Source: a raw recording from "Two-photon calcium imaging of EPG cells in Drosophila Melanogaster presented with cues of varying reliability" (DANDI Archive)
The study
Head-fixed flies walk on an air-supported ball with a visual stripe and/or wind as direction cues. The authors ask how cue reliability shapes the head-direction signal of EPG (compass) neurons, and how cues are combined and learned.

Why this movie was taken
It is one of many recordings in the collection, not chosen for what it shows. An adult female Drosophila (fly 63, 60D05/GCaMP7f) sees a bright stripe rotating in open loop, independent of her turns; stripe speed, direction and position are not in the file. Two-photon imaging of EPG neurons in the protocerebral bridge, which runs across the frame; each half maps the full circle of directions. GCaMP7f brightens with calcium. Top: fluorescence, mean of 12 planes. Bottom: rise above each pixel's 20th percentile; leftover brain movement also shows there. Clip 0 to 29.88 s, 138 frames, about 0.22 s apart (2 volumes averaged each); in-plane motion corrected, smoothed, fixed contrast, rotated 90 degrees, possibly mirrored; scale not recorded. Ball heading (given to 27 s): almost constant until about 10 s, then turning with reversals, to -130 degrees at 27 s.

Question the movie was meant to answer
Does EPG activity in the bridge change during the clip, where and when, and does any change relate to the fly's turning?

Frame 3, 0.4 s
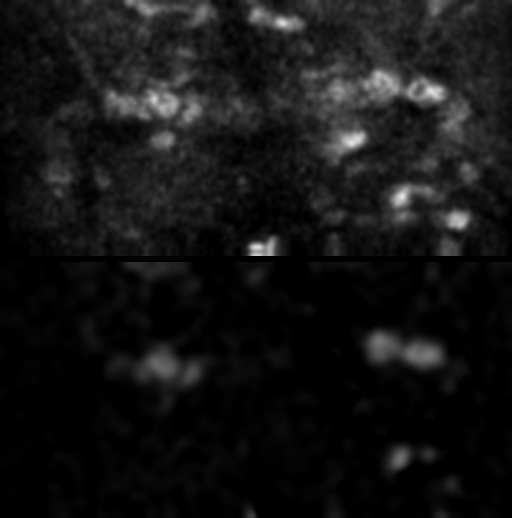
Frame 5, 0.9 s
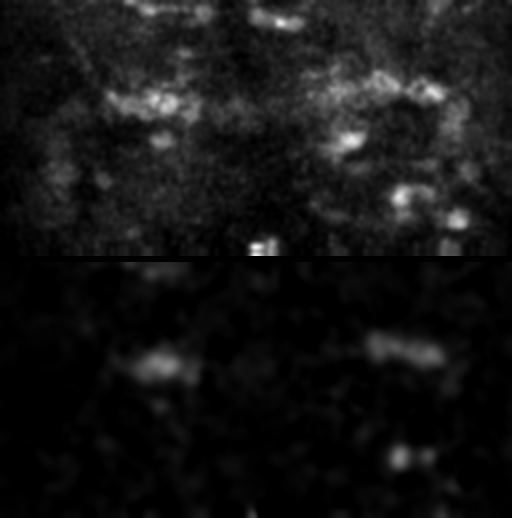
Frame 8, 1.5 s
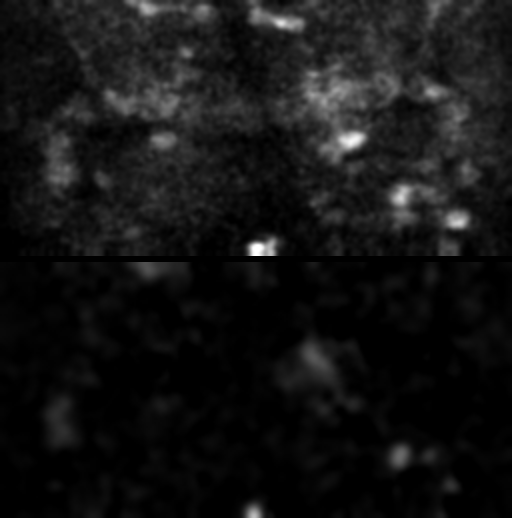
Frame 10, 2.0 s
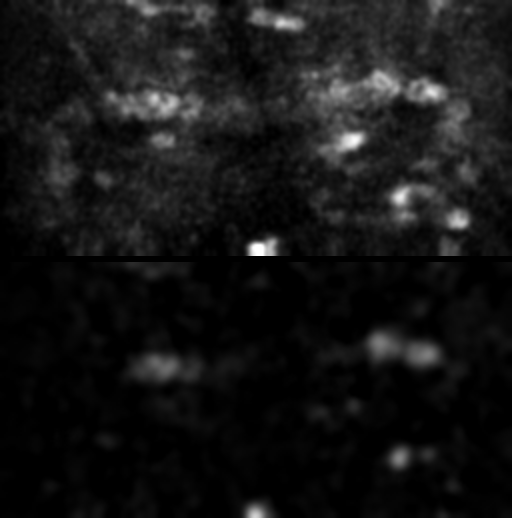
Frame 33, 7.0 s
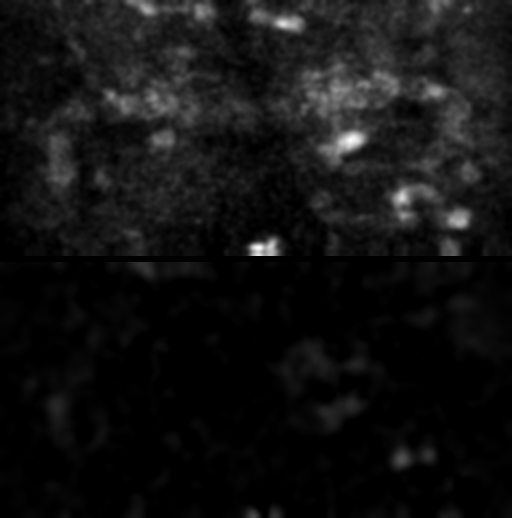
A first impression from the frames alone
The gain step looks uneven: seam glomeruli nearly silent in the weak state join fully in the strong state. Seen: before about 11 s the peak appears as two islands, left-middle with right outer-middle (0.4, 2.0, 4.1, 5.9 s) and a much fainter left-outer with right-inner pair (1.5, 3.3, 7.0 s). The right outer tip and left midline side show little or nothing. After the step the right tip is among the brightest sites (17.9, 19.6, 27.3 s), the left tip reaches similar brightness (20.3, 28.1 s), and activity bridges the midline. Inference: gain is not one multiplier for all directions. Weak visual drive may cover only part of the map, with recurrent excitation filling the seam once excitability rises, or weak activity may fall below an output threshold there. If so, the weak state may jump between two directions instead of completing circles.

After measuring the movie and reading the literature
Part of fly's compass map quiet before walking
In one of two recordings of the same fly, the compass signal grew two- to four-fold over most of the map when she began to turn while a nearly silent stretch grew seven- to ten-fold; the other recording showed nearly even growth, so this is a feature of one recording and not a rule, and its cause is untested.

Two tests needed to settle the cause, separate depth planes and stripe position, cannot be run on these clips. What can be said is what was seen, and how often.

Compass (EPG) neurons form a bump of activity whose place in the bridge stands for a direction. With a stripe circling the fly, the bump cycled every 1.90 s before and after she began turning at about 11 s. The first reader thought gain at this step was unequal: directions at the map's seam, seen at the left midline side and right outer tip, were almost silent before and joined after.

The pixels of this movie agree. The middle of each half grew 2.4- to 3.1-fold, but the right outer tip 7.7-fold (5.9-10.8) and the left midline side 9.7-fold (5.7-27). Sampling width and saturation do not explain it. The right tip was weak, not silent. Alternation between two places occurs in both states.

The proposed meaning fails its control. In the other recording of this fly, at the same response frequency and equal left-middle strength (0.255 against 0.263), the right tip was 0.72 of its neighbour, still and moving, and gain was 2.2- to 3.3-fold everywhere. Excess seam gain there was 1.06 (0.85-1.31) on the right and 1.31 (0.96-1.69) on the left, against 3.1 and 3.4 here. Fly 68 scaled 1.2- to 1.8-fold without a silent sector. So the effect appears in 1 of 2 movies of this fly and 0 of 2 testable others.

This trial therefore began with a poor seam. A biological reading (45%) is that its stripe-to-compass mapping drove a narrower or shifted range of directions: the weak sites adjoin on the standard map, and the right-middle was 34% stronger than in the sister trial. But the left-middle was not stronger. An optical reading (40%) is a depth shift at walking onset. Before walking, resting brightness was 14-25% lower than the sister's at the seam and left tip and equal in the middle; raw signal fell at the same sites, by 70-74% and 39%, and seam texture differed. The clip averages twelve planes and was corrected only in-plane, so averaging could have let a depth shift produce the pattern.

The common part, larger EPG signal during turning, is established: it correlates with rotational speed and depends largely on ExR2 dopamine neurons (PMC9729112), and amplitude but not width varies with turning (PMC5440168). The source paper fits one amplitude per bump; I found no direction-by-direction gain in the passages read. Only this one trial's uneven start remains new.

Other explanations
1. Focus/depth shift at walking onset that brings the seam into better view: about 40%. For: main still resting brightness is below the sister movie exactly at left midline (95 versus 121), right tip (161 versus 188) and left tip (115 versus 154), but equal in the middle (168/166, 167/167). The raw signal is also down at the same three sites: 74%, 70%, 39%. Right-tip fine texture before walking matches the moving template less well (0.88-0.92) than the sister's still period (0.95-0.96); left midline 0.88-0.89 versus 0.95. Off-bridge structure decorrelates. Only in-plane motion was corrected in the clip. Against: 12 slices at 5 um, so a modest shift changes only structures at the edge of the stack; the left tip lost most resting brightness (25%) but less signal than the right tip (14% resting, 70% signal); the right-middle increase of 34%. Higher resting calcium in the seam could mimic the resting and texture differences.
2. General output threshold or recurrent filling in the weak state (first reader): about 10%. For: fits this movie. Against: with equal left-middle strength (0.255 versus 0.263) the sister movie shows a full seam and near-even gain.
3. Stripe invisible in part of the panorama: under 5%. The panorama covers 360 degrees with one upper panel missing on the right; stripe position is not available.
4. Noise, sampling path or saturation: under 2%.

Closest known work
PMC9729112 (opened, passages), the nearest: EPG bump amplitude is correlated with rotational speed, 'confirming the findings of previous reports', and the relation is almost abolished by hyperpolarizing ExR2 dopamine neurons. Same: amplitude rises when the fly turns. Different: one amplitude per bump, no map of gain by direction in what I read.
PMC5440168 (opened, passages): E-PG bump amplitude, but not half-width, varies with angular velocity. Same: turning-linked amplitude change. Different: no uneven gain in the passages read.
PMC12321575 (opened, the source paper): width and amplitude by cue informativeness.
PMC10168698 (abstract only): walking changes activity brain-wide.
Left as new: only one trial with an under-represented sector before walking, cause unknown.

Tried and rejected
Rotation index for jumping: near-standing in main still (0.10, 0.17), main moving (0.18, 0.23), sister still (0.21, 0.21) and sister moving (0.17, 0.20); 0.41-0.91 in fly 30 and 0.30-0.48 in fly 68 at slower stripe responses. Not a weak-state property. Off-bridge bright bodies as focus markers: B and D brighten around walking in both movies, and B is near its lowest (about 415) in the sister movie while the seam there is active, so they may be calcium-active and are poor markers. Gradual seam filling after the step (right share 0.40, 0.48, 0.61): sister 0.54 then 0.89 in its first cycles, also a rise, so not used as evidence either way. My first draft argued that the left tip keeps most of its signal; in raw units it is down 39%, so I weakened that argument and raised the focus rival.

